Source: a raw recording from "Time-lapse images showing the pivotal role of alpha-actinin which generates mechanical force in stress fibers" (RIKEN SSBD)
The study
The authors use mouse C2C12 myoblasts expressing either an shRNA against all four isoforms of the actin crosslinker alpha-actinin or a non-targeting shRNA. They record myosin IIA and actin in stress fibers by confocal time-lapse, GFP-actin by FRAP, and the migration of sparse cells on fibronectin-coated glass or soft gel.

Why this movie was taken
It is one of several raw recordings from the single-cell migration assay, which covers knockdown and control cells on stiff and soft substrates. Nobody chose it for what it shows. Here, knockdown cells (not knockouts) were seeded sparsely on a 2.3 kPa fibronectin-coated polyacrylamide gel and grown overnight. Grey is phase contrast, with no fluorescence. One field of 353 x 265 µm (0.441 µm per pixel) was filmed at 37 °C and 5% CO2: 25 frames, 10 min apart, 0 to 240 min. No stimulus or drug is recorded. Of 7 focal planes 2 µm apart, one is shown throughout. Contrast is fixed, so bright halos can clip; drift and background are uncorrected. Stationary blurred rings or shading are probably out-of-focus material or optics (inferred), and a whole-field brightness change is probably instrumental (inferred).

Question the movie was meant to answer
How do alpha-actinin knockdown myoblasts behave on a soft substrate over 4 hours, in shape and in position?

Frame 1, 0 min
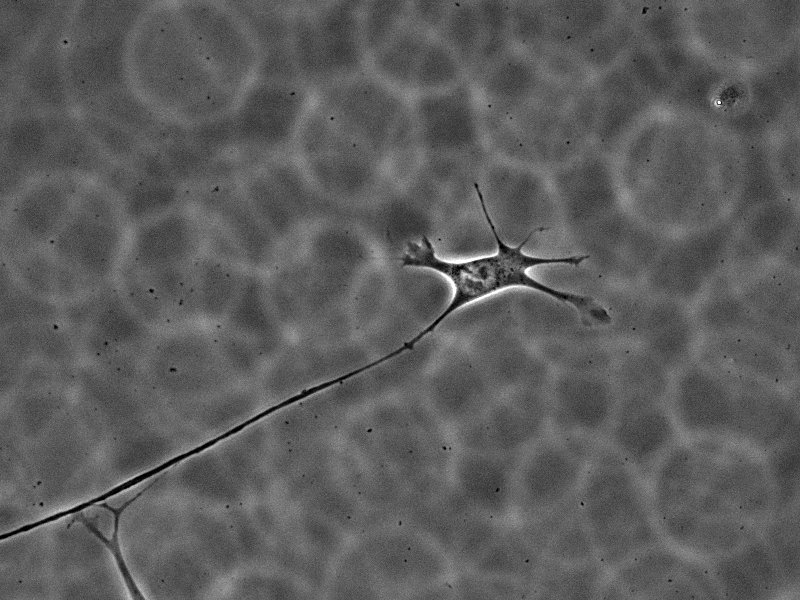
The main subject is a single C2C12 myoblast depleted of alpha-actinin, sitting on a soft fibronectin gel. Myoblasts normally crawl by pushing out actin-rich protrusions, anchoring them to fibronectin through integrin adhesions, and pulling with myosin II to advance the body and release the rear. Alpha-actinin crosslinks actin filaments in stress fibers and helps tie them to adhesions, so its loss should change how tension is built and carried. A 2.3 kPa gel also gives adhesions little resistance, which in many cells limits their growth and spreading. The movie asks what shape and movement remain under both conditions.

At the start the cell is polarized but poorly spread. Its compact body, about 35 µm long, carries several thin arms, two ending in small ruffled or fan-like tips that are probably its active, adhesive edges. The concave, smooth margins between arms suggest the cortex is still under tension, held at a few anchor points. From the opposite side runs a straight process more than 200 µm long that leaves the field, probably a tail that failed to retract, although part of it could belong to another cell. A second cell's branched process touches it near the field edge. Phase contrast cannot show stress fibers, and one frame cannot give direction of travel.

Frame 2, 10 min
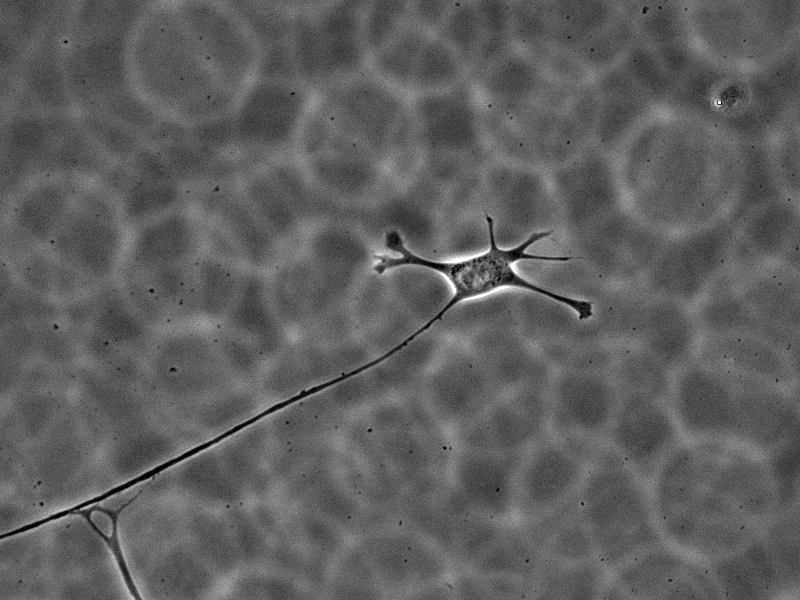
The cell is remodelling its arms independently while its body stays put, so protrusion and retraction are not yet adding up to migration. The arm on the tail side of the body lengthens by about 12 µm and its ruffled end splits into two tips, probably from Arp2/3- and formin-driven actin assembly at separate adhesive sites. Over the same 10 min, the thin upper arm loses about half its length and the broad fan on the opposite arm pulls back several micrometres into a dense knob, as expected if weak adhesions gave way and myosin II drew the tip in. A small neighbouring arm thickens. Such turnover shows the depleted cell still protrudes and retracts. Without a control, it cannot be assigned to alpha-actinin loss or gel softness.

The long process stays connected and gently curved near the body, where its swelling is lost or has moved. The second cell also reshapes its branches beside it: one shortens, and another still touches the process.

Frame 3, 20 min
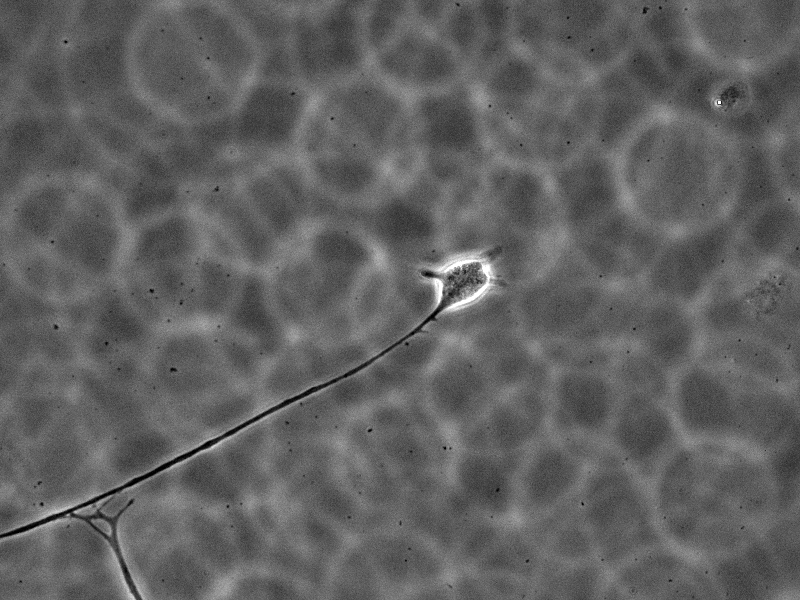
The cell has abruptly lost its spread shape: within 10 min it withdraws nearly every arm and contracts into a thick, compact body, most likely because it is entering mitosis. A nucleus with dark nucleolus-like bodies was plain at 0 min and fainter at 10 min; now no nuclear outline can be made out and the interior is evenly granular, as expected after nuclear envelope breakdown, though the greater height could also hide it. In other cells, CDK1-cyclin B1 dismantles focal adhesions at mitotic entry, which permits rounding (PMC9106588). The roughly 40 µm arm with the dense tip is gone, and the forked arm on the tail side is a stub of about 10 µm. The brighter halo shows a taller body, and the blurred stubs on its far side have probably lifted off the gel.

The long process did not give way. The body shifted about 8 µm toward it, as expected if it remains the main anchor while the opposing arms stop pulling. So this is rounding and recoil rather than protrusion-led migration. Adhesion failure alone or early death could also round a cell, but no blebs are visible; chromosomes cannot be seen.

The second cell keeps remodelling its branch tips.

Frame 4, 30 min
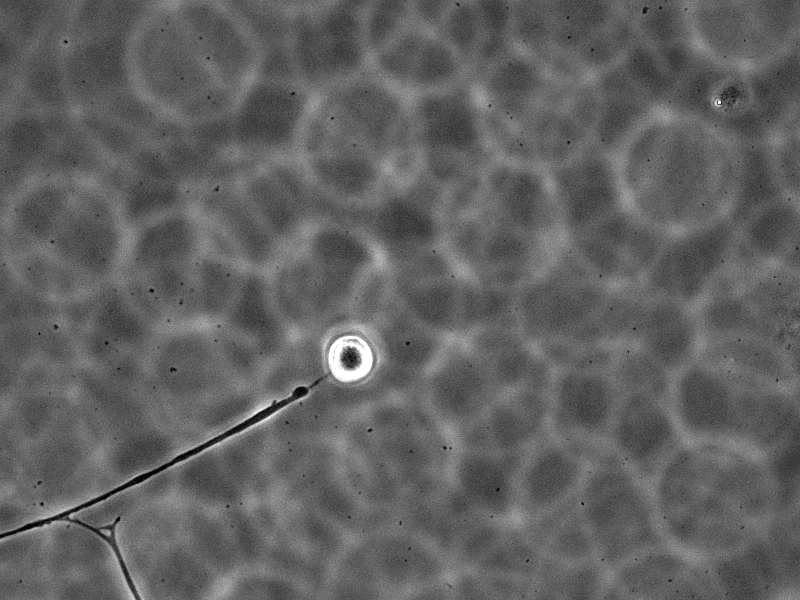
The cell has lost its remaining spread attachments and recoiled along the long process. Its body has become a sphere about 20 µm across and has moved roughly 60 µm toward the process within one interval. All its arms are gone, so this is passive or contractile retraction, not protrusion-led crawling. Complete rounding after the nucleus faded from view fits mitosis, whose loss of focal adhesions would leave little to hold the body in place. Elastic tension stored in the process, with myosin II, could then pull it along; the process has straightened and its near part has thickened, as expected of a shortening strand.

A blurred thread about 13 µm long now links the body to a dense bulb on the process. This tether may be stretched membrane and cytoskeleton, with the bulb holding gathered cytoplasm, but the bulb could also be the tip of another cell's process. The strong halo and blur suggest the body stands above the gel. Chromosomes are not visible, so mitosis is still an inference.

The process bends slightly where the second cell's branch touches it, so that branch may be adhering and pulling.

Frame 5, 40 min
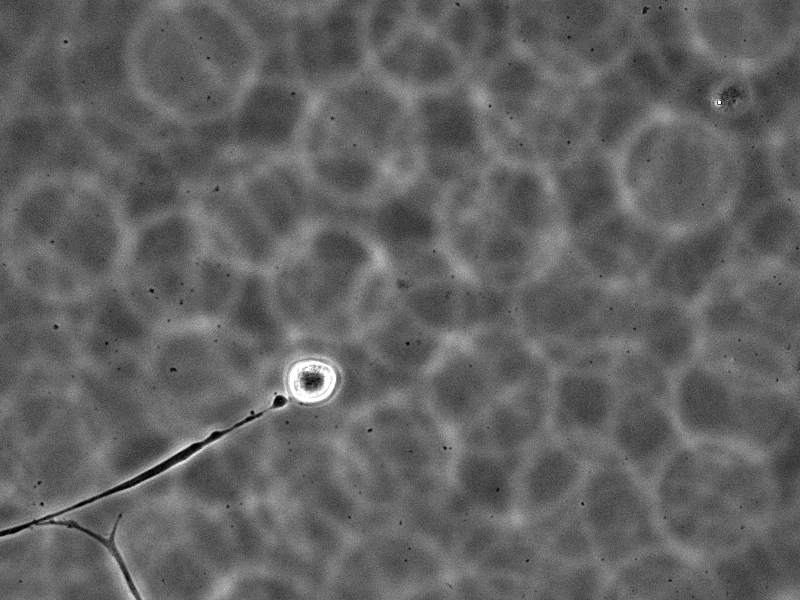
The rounded cell is still being drawn along the process, but more slowly: about 19 µm in this interval against roughly 60 µm in the last, as expected when stored tension is running down. No protrusions re-form, so the cell is still not crawling. The tether has shortened until the bulb nearly touches the body, which fits elastic recoil or myosin II contraction.

The near end of the process is moving the same way, ahead of the body. Its bulb and a small side spur both shift about 10-11 µm toward the field edge, and the second cell's contact moves similarly, suggesting it is being dragged along. The near part thins and beads while thickness gathers farther away, so cytoplasm is probably being redistributed along the process. Tension is therefore probably pulling bulb and body together toward a distant anchor. The process ran smoothly out of this cell's body at 0-20 min, so it is most simply the cell's own tail; another cell's retracting tail towing the body is possible but not needed.

The body is now slightly oval and shows no cleavage furrow or clear blebs. This fits a cell still in mid-mitosis, but neither mitosis nor survival is proven yet.

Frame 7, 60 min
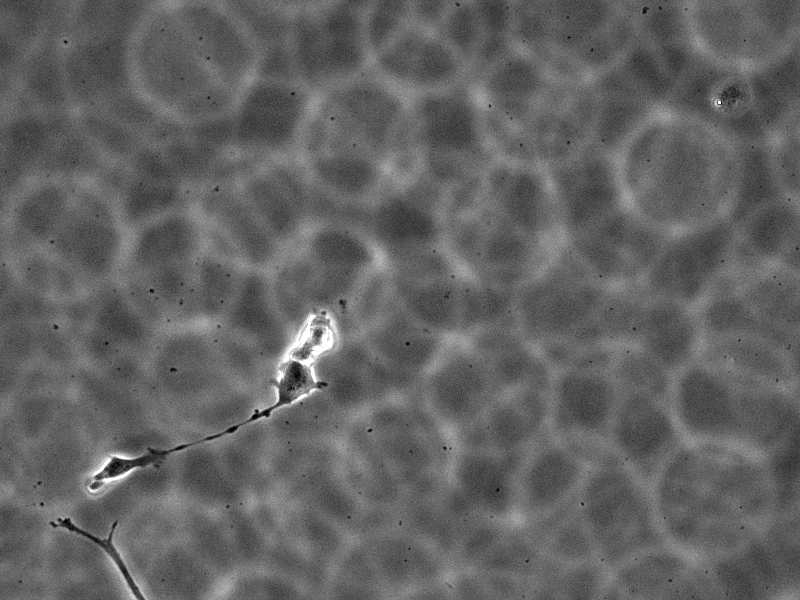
The rounded cell splits into two lobes and begins to re-spread, so the earlier rounding was probably mitotic rather than only loss of adhesion. At 50 min, a bright irregular mass bulges beside a smaller round one. By 60 min, a flattened part with spiky edges meets a tall, lobed part about 25 µm long at a narrow waist. Two lobes appear about 30 min after the nucleus was lost from view, a timing that fits cytokinesis, in which an actomyosin ring pinches the cell and the daughters then re-adhere through integrins. Chromosomes are not visible, so a single blebbing, re-spreading cell remains possible. The upper part has swung around its partner and is probably still weakly attached.

The process now runs directly into the flattened part: the large bead beside the body at 50 min is gone, probably absorbed, while smaller beads still dot the thin stretch. Its far end has pulled free and retracted at least 40 µm into view, ending in a thick, bright-edged swelling. No large body lies beyond it, which further weakens the towing idea, although the swelling could itself be a small cell. The second cell's branch had already lost contact by 50 min, so it was not a lasting anchor.

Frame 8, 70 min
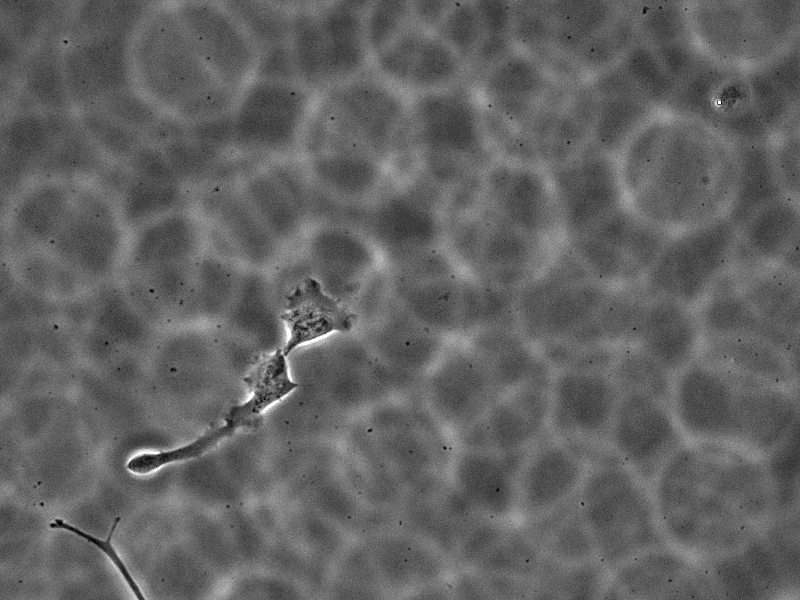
The two lobes are now spreading as separate bodies pulling away from each other, which strengthens the reading of late cytokinesis. The tall upper lobe has lost its halo and flattened into a fan about 30 µm across, with a ruffled edge facing away from its partner, as expected when Arp2/3-driven actin assembly and new integrin adhesions restart after division. The partner has moved about 11 µm the other way and flattened too, leaving only a thin bridge with smooth concave margins beside it, probably under tension. A distinct nucleus in each half would settle it, but neither is clear.

The process has shortened from roughly 90 to 60 µm and thickened evenly, its beads gone. Its smooth terminal bulb moved about 19 µm inward, so it now looks like one daughter's retracting tail rather than a separate cell. Depleted cells can therefore still spread within minutes and retract a tail on soft gel.

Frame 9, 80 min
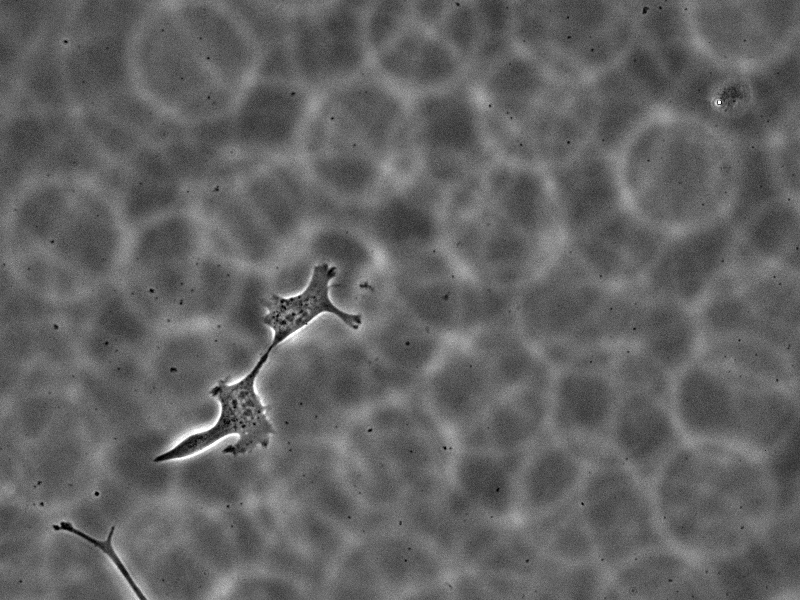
The two probable daughters are pulling apart, with a bridge still joining them. Their bodies are now about 51 µm apart, up from 35, and the short neck between them has been drawn into a thin strand about 18 µm long. The lower daughter does most of the moving, about 18 µm toward its tail. It also spreads a new jagged lamella beside the tail and a small arm opposite, so actin-driven protrusion and fresh adhesion probably help stretch the bridge. What this does to the final cut is uncertain: fibroblast traction was proposed to thin and break the bridge, but in HeLa cells high bridge tension delays abscission (PMC9730121). A pale oval with dark nucleolus-like spots is becoming visible in each body, clearest in the lower one, as expected when nuclei re-form after division.

The upper daughter's fan has resolved into two arms with ruffled tips. The edge between them has drawn back into a smooth concave arc, as expected when myosin II tightens the cortex between two adhesive sites. It has regained the mother's multi-armed form.

The tail has halved to about 30 µm, mainly because the body advances onto it, while its tip pulls in about 12 µm. Its end bulb has become a taper, probably as cytoplasm returned to the body.

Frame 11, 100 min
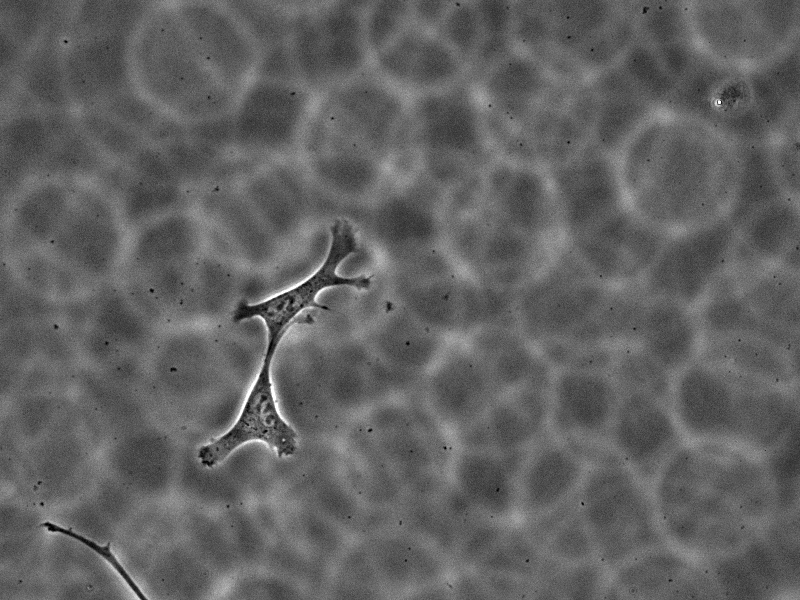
The two probable daughters stop separating and finish respreading: their bodies stay about 50 µm apart while both rebuild their arms. At 90 min the lower daughter pushed a broad, flat protrusion up to its sister, where the thin strand had been, and by 100 min this had narrowed into a smooth-sided neck. A pale lamella ending in a dark tip now runs along the upper daughter's flank from the top of this neck, so the lower daughter's arm probably overlaps its sister. The present link is therefore probably a new cell-cell contact rather than the original bridge, although a fine bridge could be hidden in it, and phase contrast cannot show whether abscission has occurred.

The lower daughter thins and then loses its old tail, while the newer lamella beside it becomes one of two ruffled feet joined by a concave edge. The upper daughter extends its leading arm about 20 µm, grows an opposite arm and withdraws an older one to a spike. This exchange probably reflects fresh actin assembly at new integrin adhesions and myosin II-driven retraction elsewhere. By 90 min each body shows a distinct oval nucleus with dark nucleolus-like spots, strengthening the division reading.

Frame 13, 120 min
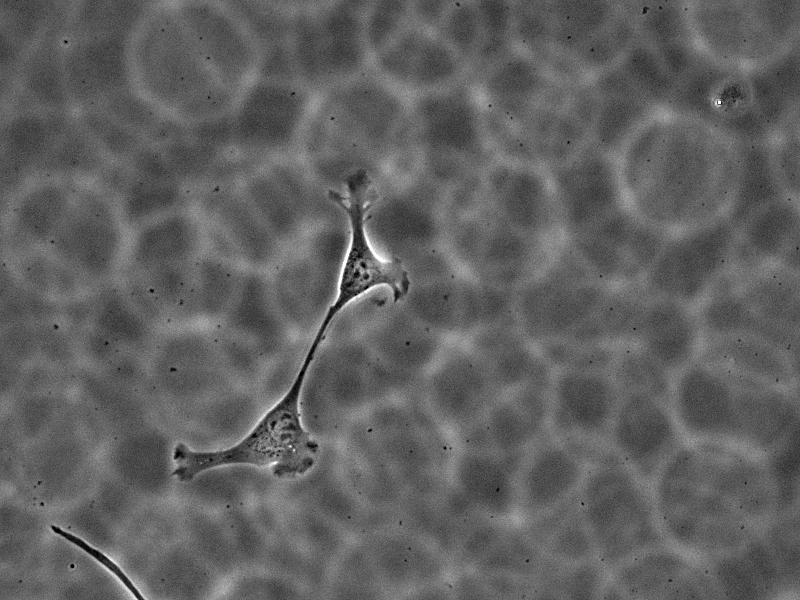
The upper daughter is now truly crawling, the clearest protrusion-led body movement so far. Its body travels about 20 µm, then 15 µm, in successive 10-min steps, following a leading arm that advances about 23 µm and ends in a ruffled, splayed tip. At 110 min its rear arm had been drawn into a thread with the dense tip still in its original place; by 120 min the arm is gone. That tip was therefore probably an adhesion that held until tension, from myosin II and the advancing body, released it. Its side arm also broadens into a ruffled lamella.

The lower daughter moves about 14 µm the other way, lengthening one foot and widening the other. The bodies are now about 80 µm apart, and the link stretches into a strand roughly 40 µm long without breaking. The flap where it meets the upper body at 110 min shrinks to a small shoulder by 120 min, which fits an overlap between cells being peeled back, so contact is likelier than an original bridge but not proven. Dark nucleolus-like spots in both bodies further support two nuclei.

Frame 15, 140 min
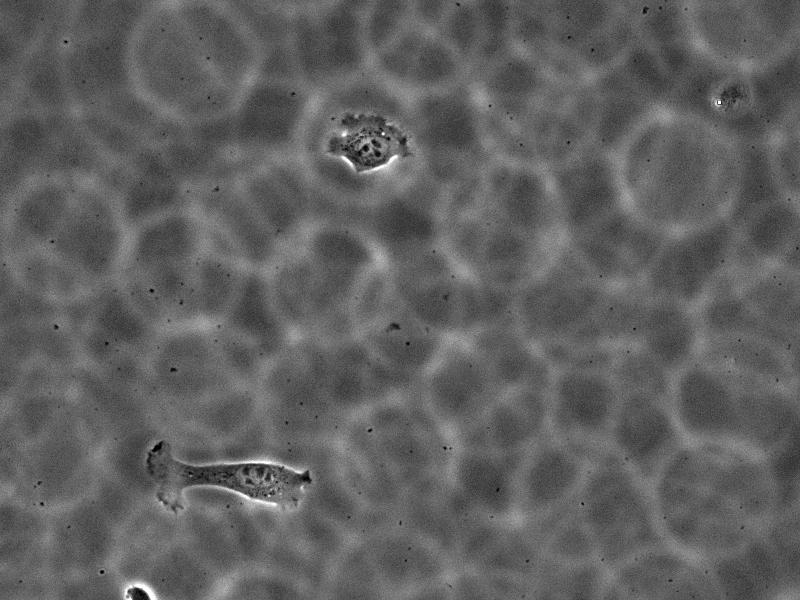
The two daughters have now separated completely and each crawls away with its own front, so division ends in two independently migrating cells. At 130 min the link had been drawn into a straight thread about 75 µm long; by 140 min it is gone and the bodies are roughly 150 µm apart. Opposing traction probably broke it, though whether this was abscission or rupture of a later contact stays unresolved. One clear nucleus with dark nucleoli in each cell makes division nearly certain.

The upper daughter's body advances about 22, then 33 µm, while its front gains only about 25 µm overall. Its body therefore caught up with a held front, probably by myosin II contraction and recoil once the rear drag vanished, leaving a short, broad, ruffle-fronted cell. The lower daughter elongates: one foot fans to about 30 µm while the opposite foot narrows to a tip.

Near the field edge, another cell's process recoils about 40 µm, then only a few more, ending in a bulb, as elastic tension dissipates.

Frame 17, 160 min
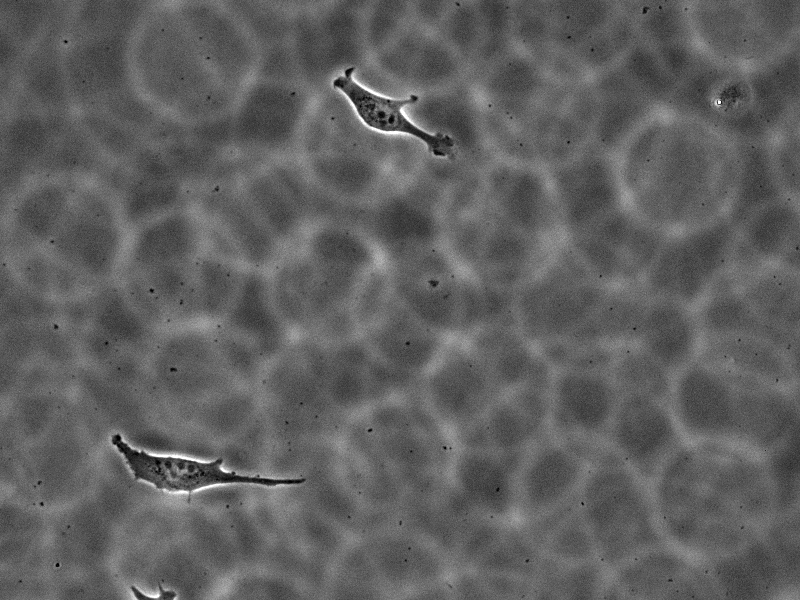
The two daughters now behave differently: the lower one migrates persistently, while the upper one loses its single front and stalls. The lower daughter's nucleus advances about 27 µm, then 8 µm, behind a lamella that first fans out, then collapses into a narrow arm with a dense knob. A dark mass inside the fan at 150 min may be a ruffle folding back. Its rear tip barely moves, so the trailing half is drawn into a tail roughly 36 µm long. Rear adhesions therefore outlast the advance, which supports a similar origin for the long process seen at the start.

The upper daughter's broad front splits into several arms by 150 min, and by 160 min two opposing arms stretch it to about 60 µm, with a thin side arm remaining. Its body moves about 12 µm, then 4 µm, probably because rival adhesions pull against each other. Concave edges suggest myosin II tension between them. Depletion on soft gel thus leaves protrusion intact, but whether this unstable polarity differs from controls cannot be judged here.

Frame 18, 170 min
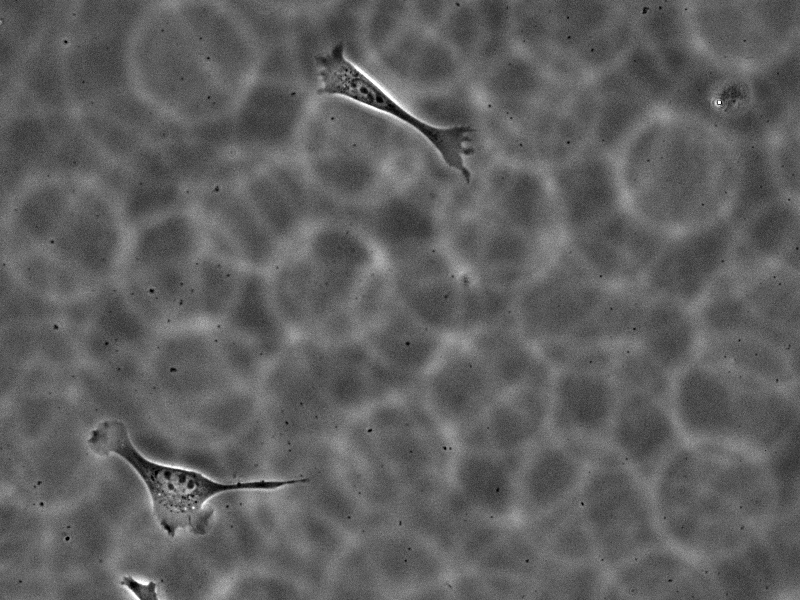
Both daughters are now pulled between rival fronts, so protrusion is vigorous but yields little net migration. The upper daughter withdraws its thin side arm and becomes bipolar, stretching from about 60 to nearly 80 µm. Both ends spread: one opens into a spiky-edged lamella beside the nucleus, the other into a fan about 24 µm wide with finger-like tips. The body shifts roughly 13 µm away from the fan, so the stall has eased, probably because the nearer end now pulls harder. The thin, straight middle suggests tension between two adhesive ends.

The lower daughter's persistence ends. Its collapsed knob re-spreads into a flat fan while a new lamella extends almost 20 µm from the body's flank, probably through local Rac- and Arp2/3-driven actin assembly. The nucleus moves only about 5 µm, toward this new lamella. The tail tip stays put, so that rear adhesion still holds. Bright vesicles near the new lamella may be macropinosomes, though phase contrast cannot identify them.

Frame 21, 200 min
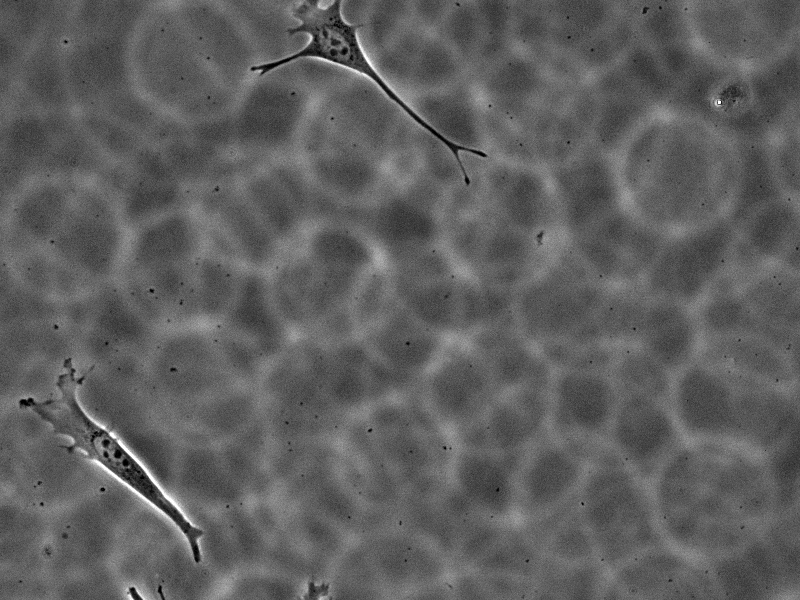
Both daughters resolve the tug of war: one set of fronts wins and the losing lamella becomes the rear. In the lower daughter, the old tail finally lets go between 180 and 190 min, leaving a faint thread, probably a retraction fibre. Its nucleus then speeds up, moving about 5, 12 and 21 µm per 10 min toward the broad fan. The flank lamella, which had kept growing at 180 min, collapses into a narrow forked tail by 200 min, while the fan splits into dense-tipped arms. Losing rear drag and shifting Rac-driven actin assembly toward the fan could together explain this; a passing dark mass in the fan may be a ruffle.

The upper daughter's far fan shrinks to two prongs whose tips stay nearly fixed, while its opposite end builds new spread arms. Its nucleus advances roughly 25 µm, drawing the cell into a tail over 50 µm long. Thus both depleted cells can repolarize on soft gel, but adhesive rears still release late.

